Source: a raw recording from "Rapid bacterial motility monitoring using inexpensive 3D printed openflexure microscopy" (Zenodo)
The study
A miniature antibiotic susceptibility assay. Pseudomonas aeruginosa or Escherichia coli, about 1e8 CFU/mL, are added to the open end of 200 µm microcapillaries of 0.4% Mueller-Hinton soft agar with gentamicin, ceftazidime or no antibiotic. One inlet per condition is filmed.

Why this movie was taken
It is the P. aeruginosa ATCC 10145, ceftazidime 0.5 µg/mL condition. Cells are unstained, in LED bright field. The capillary runs horizontally; its inlet is probably at the dark zone on the right (inferred). Top: grey bright field. Bottom: the same field minus its median over time, band-pass filtered and amplified; moving cells are small dark or bright dots depending on focus, and stationary things, including non-moving cells, vanish. Wall or debris outlines and field-wide grain changes come from drift or compression. The focal plane is thinner than the capillary. About 0.6-0.7 µm/pixel (inferred). 120 frames, each the mean of 2 camera frames, about 0.133 s apart (timing approximate): a 16 s excerpt from 41.7 s into the file. Time since adding bacteria and temperature are unknown; no stimulus is recorded during the excerpt.

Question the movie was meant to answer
Are there moving bacteria at the inlet and in the agar at this ceftazidime concentration, and if so, where and how do they move?

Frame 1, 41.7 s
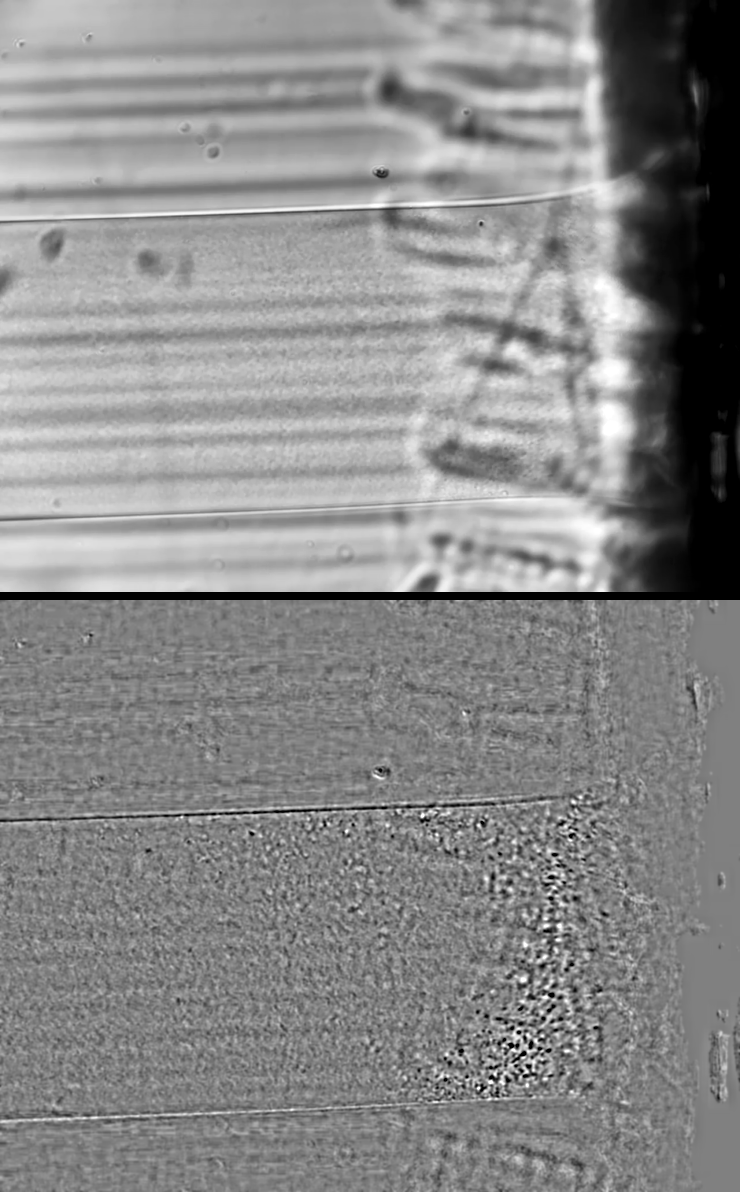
Pseudomonas aeruginosa is a rod about 2 µm long, driven by a single polar flagellum whose rotary motor runs on ion-motive force. In other work its free swimming peaks near 30 µm/s; in soft agar it alternates short runs, reversals and pauses in pores, and pores already average only about 0.7 µm in 0.2% agar (PMC13188907). The 0.4% gel here is probably tighter still, so spreading into the capillary requires working motors, cells short enough to escape dead ends, and luck in finding gaps. Ceftazidime does not target the motor: it acylates the wall enzyme PBP3 (PMC3025346) and blocks septal wall synthesis, so susceptible cells typically elongate into filaments and later lyse. The assay asks whether 0.5 µg/mL, probably below the inhibitory concentration for this strain, leaves swimmers able to invade.

At this moment the inlet holds a dense population of cells. Compact dots crowd a band across the lumen just inside the mouth, thickest beside one side wall, while a sparser trail follows the opposite wall deeper into the gel. The central agar farther in shows few distinct cells. The dots look short rather than filamentous, though defocus limits that judgement. The band may mark a liquid-agar boundary or crowding near oxygen. Surviving the subtraction shows only that the dots change position or focus; one frame cannot separate swimming from drift or Brownian jiggling.

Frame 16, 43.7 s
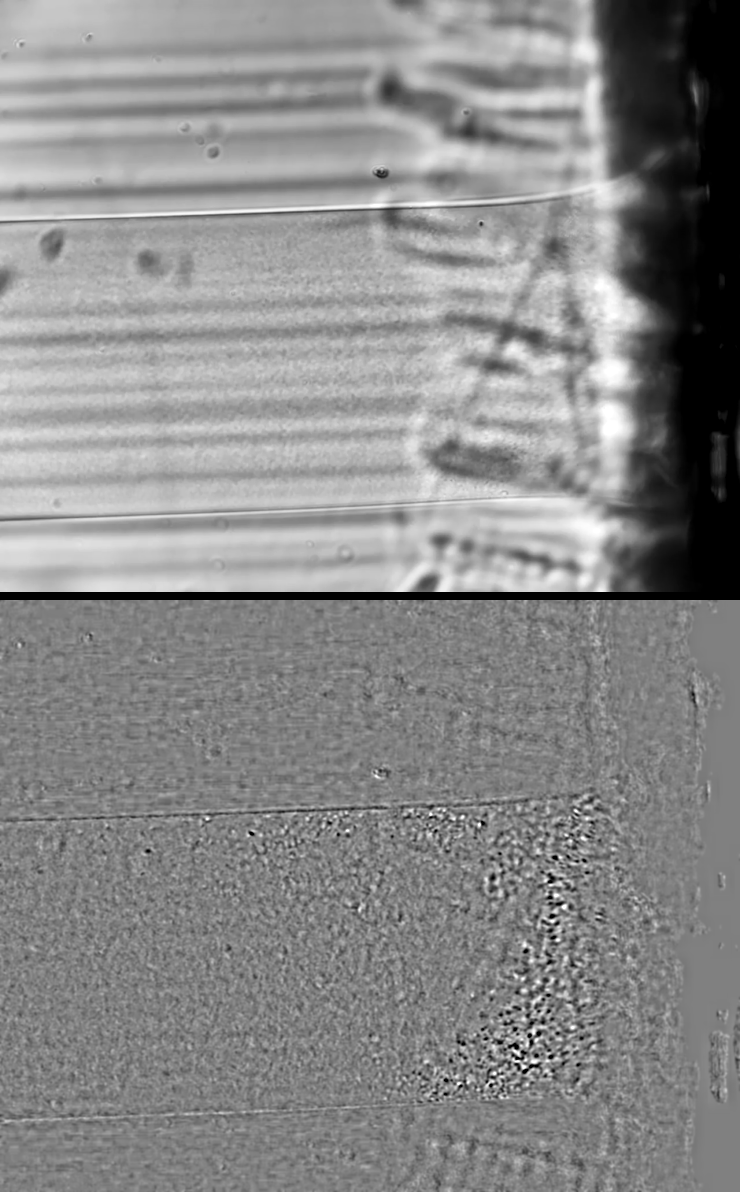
The population at the inlet jostles in place and goes nowhere as a whole: over two seconds the dots in the band gradually rearrange, while the band keeps its outline and its inner edge does not advance. The change is slow. About half of the pattern is still recognisable after 0.7 s, and dots that can be followed shift by only about 0.8 µm in that time. Diffusion alone should move a suspended rod this size about that far, so the rearrangement does not require working flagella. A population swimming at tens of micrometres per second would scramble the pattern within one or two views. Focus changes contribute too, and crowding could hide a minority of fast cells. The dots show no shared direction, which argues against bulk flow.

The sparser trail along the opposite wall also persists. Farther in, one dark dot beside that wall holds its place throughout, possibly a cell stalled in a gel pore or attached to the plastic.

This reading fits cells that are suspended but not running, or hemmed in by gel. It does not show whether their motors are powered, and two seconds is too short to judge invasion.

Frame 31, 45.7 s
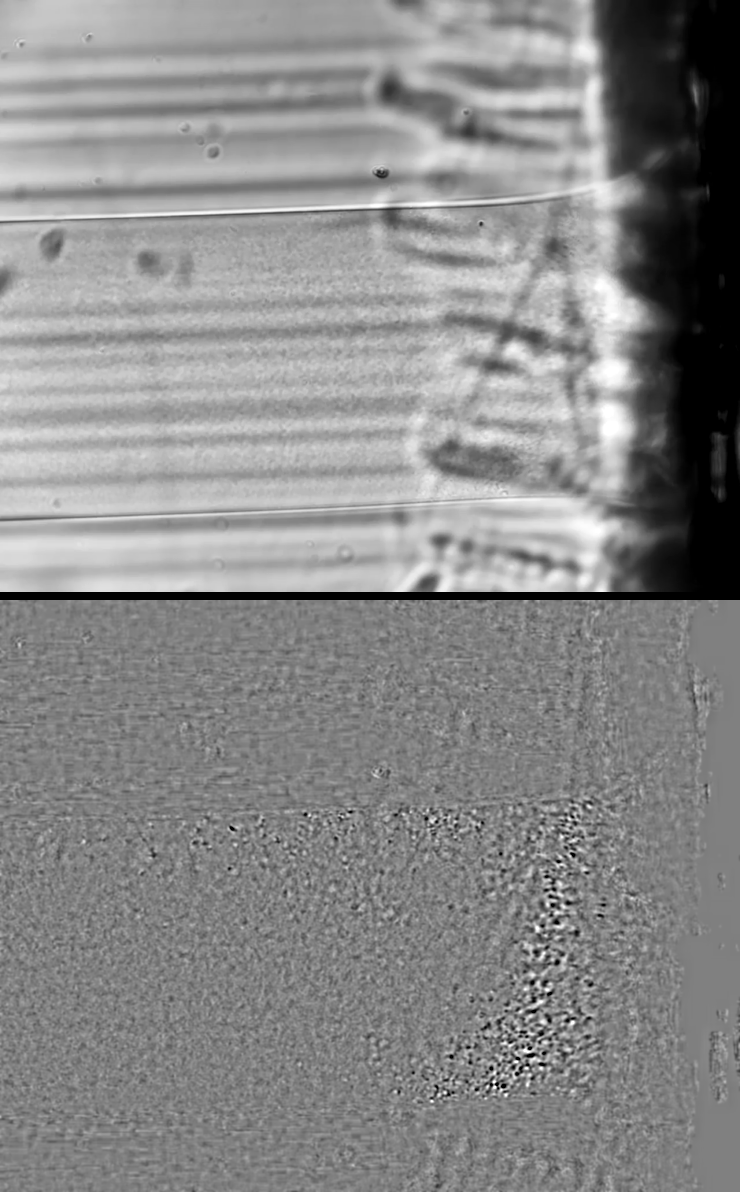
The cells keep mixing locally within the same territory rather than invading as a front. The pattern in the band is still mostly intact after a few tenths of a second and takes a second or two to be replaced, with individual dots wandering about 1.6 µm in 2 s. That is at or only slightly above what diffusion gives a rod this size, so powered motors remain unproven; cells wriggling in tight spaces would look similar. No dot makes a sustained run through the band, although fast swimmers could be lost in the crowd. The band's inner edge stays where it was.

The trail beside the opposite wall can now be traced as scattered dots deeper into the capillary. Cells may have reached there earlier, perhaps where gel meets plastic imperfectly and leaves a wetter path, but fading of the wall outline also makes them easier to see. In the central gel, a small cluster shimmered in place for about 1.5 s and then faded, as expected for cells held in a pore or for fixed texture unmasked by slight drift.

The dot that earlier held its place beside that wall must be paused temporarily or wriggling, unless drift exposes it, because a cell fixed for most of the excerpt would be subtracted away.

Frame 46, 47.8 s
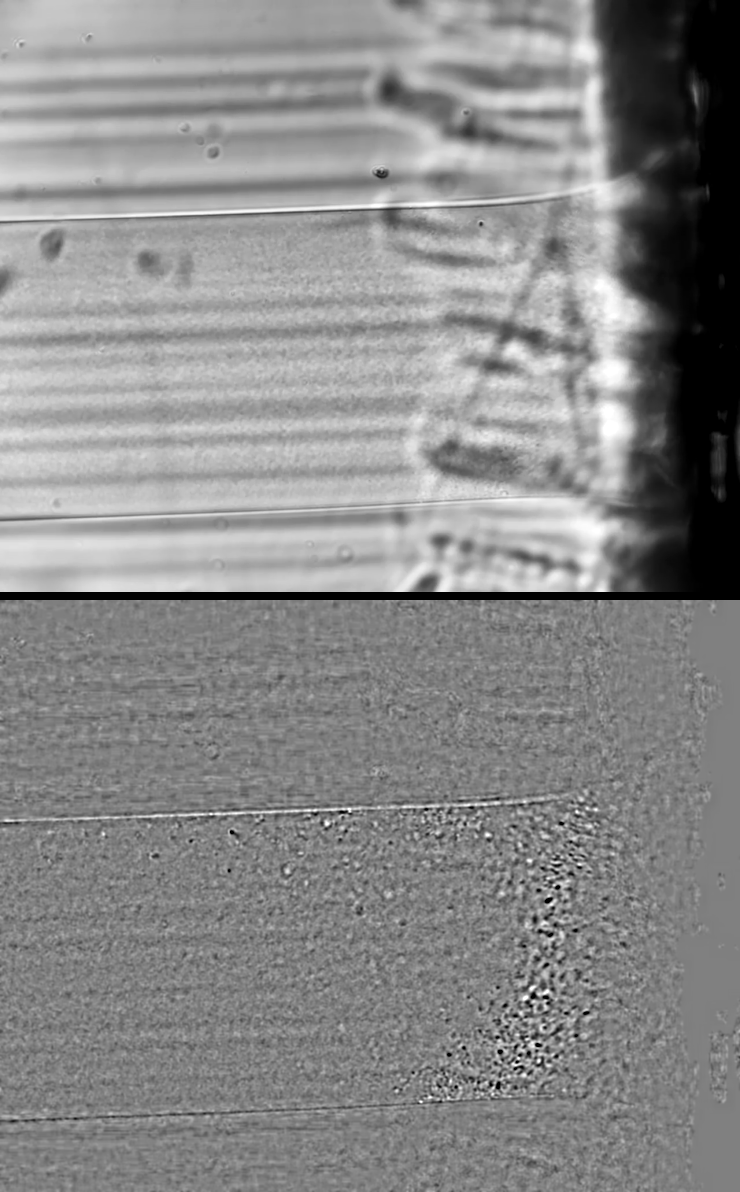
The cells still mix within the inlet band without advancing: its inner edge beside the wall where it is thickest stays where it was, so six seconds have produced no visible invasion front. Most of the fine pattern is replaced over the two-second interval, but over any 0.3 s about three quarters of it persists, as expected of cells that diffuse or wriggle rather than run. Its dots look coarser by the end, more likely from a slight focus change than from filamentation.

In the central gel, a single dark dot becomes clear by about 46.8 s and stays in place for the next second. It sits within about 5 µm of where the cluster shimmered earlier and has no visible approach path, so it is more likely a body already held there than a cell that swam in.

The opposite-wall trail persists without clear inward progress, which weakens my suggestion of cells pushing along it. The strengthening wall outline shows drift of about a tenth of a micrometre, which can also unmask stationary cells, so the long-lived dot there need not be wriggling.

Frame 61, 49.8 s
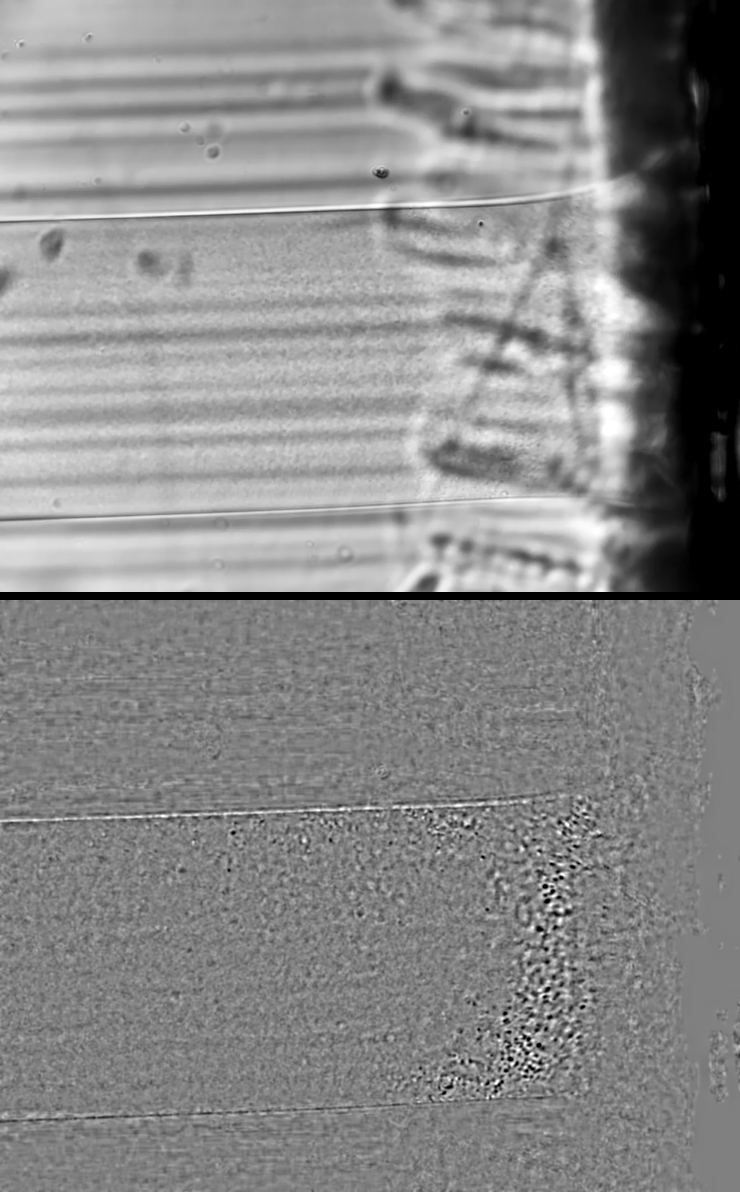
The population at the mouth holds a steady state: cells keep shuffling locally within the band, but its inner edge makes no net advance over eight seconds. The shuffling has no shared direction and no dot makes a sustained run. That fits cells hemmed in by gel, or suspended and diffusing in a pocket of liquid, as well as slow powered motion; it does not show that flagella drive it.

The opposite-wall trail now separates into two parts. Close to the mouth, a knot of changing dots beside the plastic stays distinct as the wall outline weakens, so cells there probably do move, at least by jiggling. Deeper in, the scattered dots fade together with that outline, as stationary cells or debris would if drift lessened.

The dark dot in the central gel still holds its place and weakens with the drift signal by the end, as a fixed body would. Convincing cell motion is therefore limited to near the inlet, with no resolved invasion deeper into the agar.

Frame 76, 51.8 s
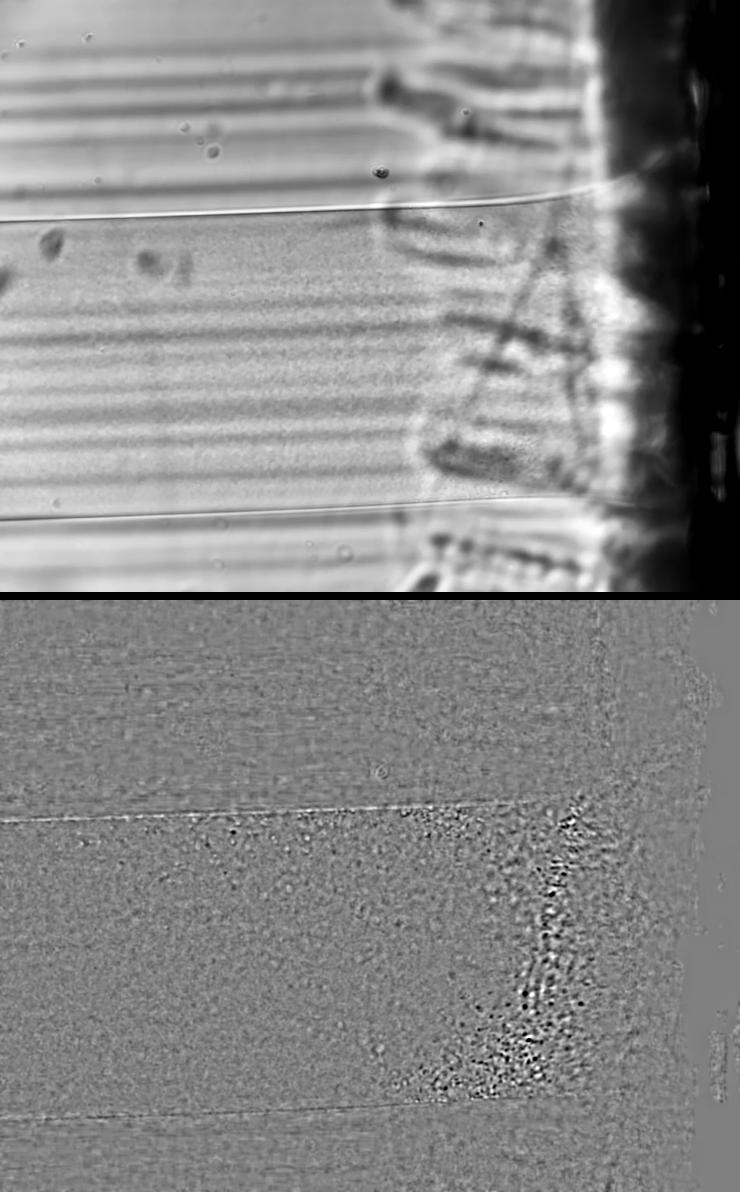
The cells are still confined near the mouth, and the mid-lumen part of the band thins only slightly by about 51.4 s. Its contrast drops by about a tenth while the number of dots there stays within its usual scatter, so a small change of focus is likelier than cells leaving. The corner beside the wall where cells were always thickest stays crowded with slowly rearranging dots.

At the mouth side of that corner, one dark body behaves differently from the jostling crowd. Since 41.7 s it has crept about 18 µm, diagonally inward and toward the opposite wall, at just under 2 µm/s. Diffusion should carry a rod only a few micrometres in ten seconds, so a slow local current or a cell gliding along a surface is needed. Its neighbours do not all follow it, and nothing shows which it is.

By the end, the mid-lumen strip holds short streaks running along the band. Slight drift of a boundary or video compression would draw such parallel lines, so they are not evidence of ceftazidime filaments.

The knot beside the opposite wall keeps changing even as the wall outline weakens. Deeper along that wall, one compact dot stays put for about 1.5 s and is gone by 51.5 s, through escape or defocus. The band's inner edge has made no clear advance over ten seconds.

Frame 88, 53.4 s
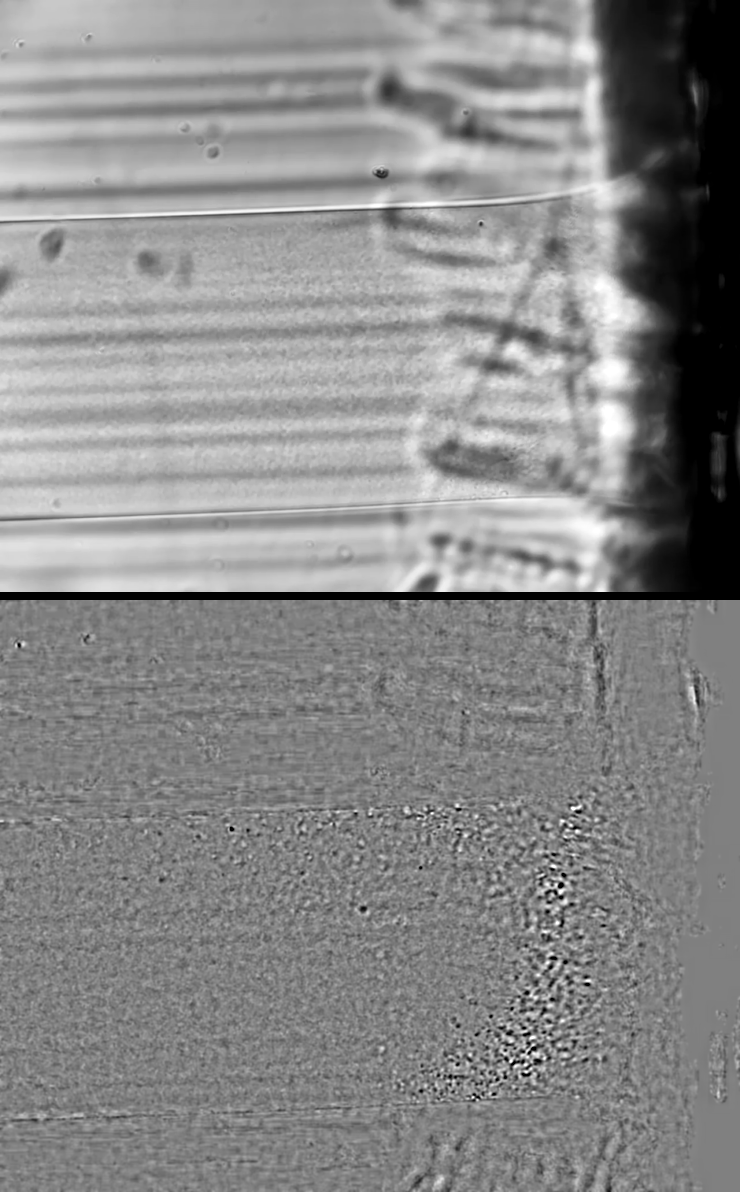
One faint cell may be travelling inside the agar. Well inward of the band, about 15-20 µm from the opposite wall, a dot that appeared near 51.0 s moves smoothly inward and toward that wall, covering about 11 µm by 53.4 s at roughly 5 µm/s. Diffusion would carry a rod under 2 µm in that time and the dots around it barely move, so slow flagellar progress through gel or along a wetter path near the wall is the likeliest cause. It is a single weak trace, and it did not demonstrably come from the mouth.

The band at the mouth is unchanged. The slightly thin mid-lumen strip looks full again by about 52.1 s and its parallel streaks are gone, in the same step as fixed texture across the field softens, so a focus or image-compression change explains it better than migration.

Within the band, a group of dark spots in mid-lumen holds nearly the same place from about 52.9 to 53.4 s while finer dots around it change. These may be cells held by gel or neighbours.

In the central gel, the dark dot that strengthens by 52.6 s lies where one stood at 46.8-49.8 s, so it is a fixed body and not evidence of invasion. The band's inner edge still has not advanced, and the opposite-wall knot persists.

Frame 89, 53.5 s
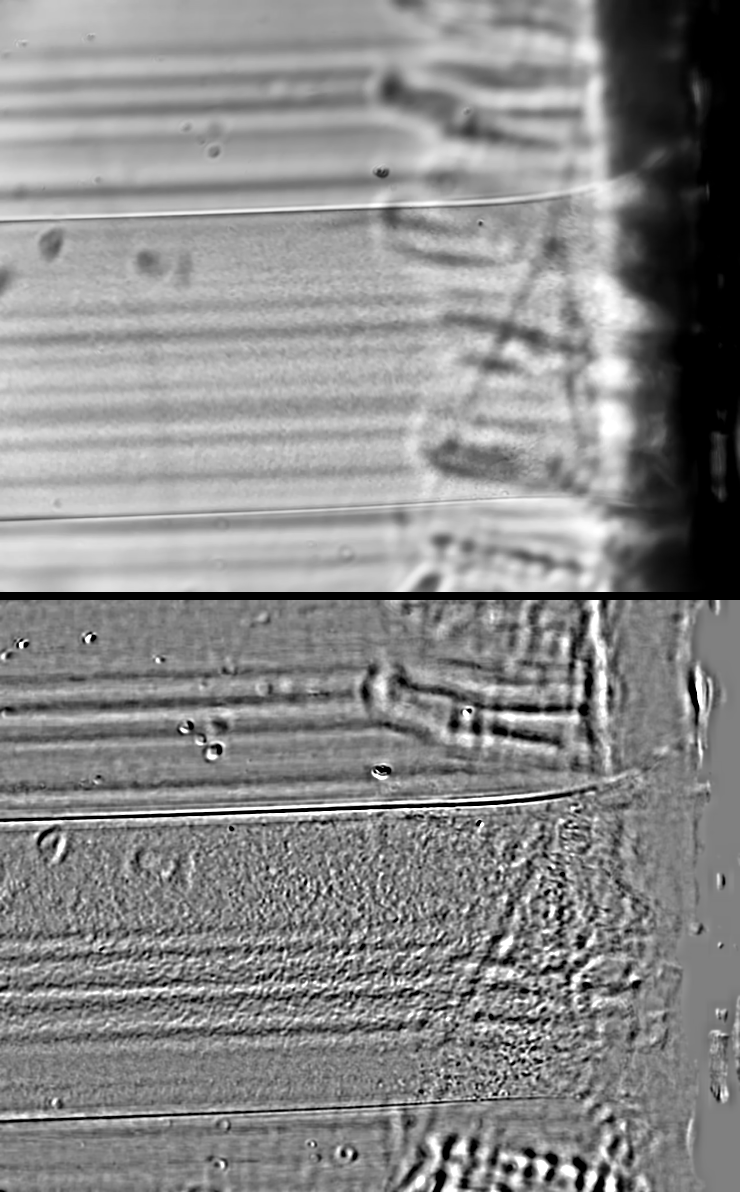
The bacteria have not suddenly mobilised. Between 53.4 and 53.5 s the whole preparation shifts by about a quarter of a micrometre across the capillary and blurs: both walls, the debris and the fixed structures outside the capillary all become outlined in the same step, and fine detail throughout the field softens. No cell behaviour could do that, so the grain that now fills the central gel is not evidence of invading swimmers. Most of it matches what a small displacement of the static background would produce, so it comes from the gel, the plastic or non-moving cells, which this contrast cannot tell apart.

The cells probably carry on jostling as before. Fine, compact dots are still crowded in the corner beside the wall where cells were always thickest, but mid-lumen cells and the opposite-wall knot are now mixed with unmasked structure, so I cannot judge their motion or the band's inner edge. The dot that was travelling near the opposite wall is also lost in the grain, so its later path is unknown. The evidence about movement therefore rests on the earlier, steadier frames.

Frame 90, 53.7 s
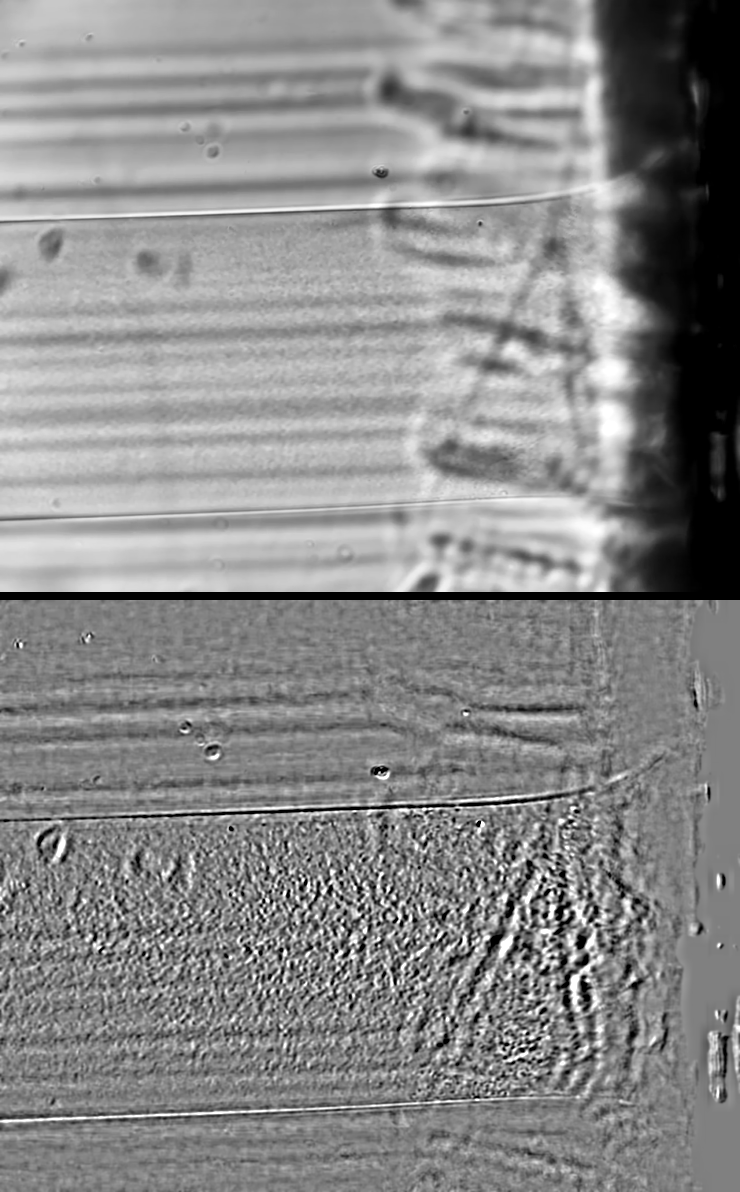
The bacteria show no resolved new movement into the gel. Between 53.5 and 53.7 s, the outlines outside the capillary fade sharply while the grain in the central lumen becomes stronger. That grain is static: four fifths of its contrast is what a displacement of the fixed background by about half a micrometre along the capillary would give, and debris within the lumen's outline is displaced by the same amount. The gel therefore did not visibly slide against its surroundings, and the grain reports gel texture or bodies held in it, not swimmers.

Its density points the same way. About 1e8 cells/mL would put only tens of cells in a 10 µm slice of this area, although locally concentrated cells cannot be excluded.

At the mouth, the oblique edge that was already outlined at 53.5 s becomes sharper. It could be a gel boundary or a mark on the cut end of the plastic. The compact dots in the crowded corner and the small knot by the opposite wall remain distinguishable among the unmasked structure, but their motion cannot be judged in this step, nor can the band's inner edge.

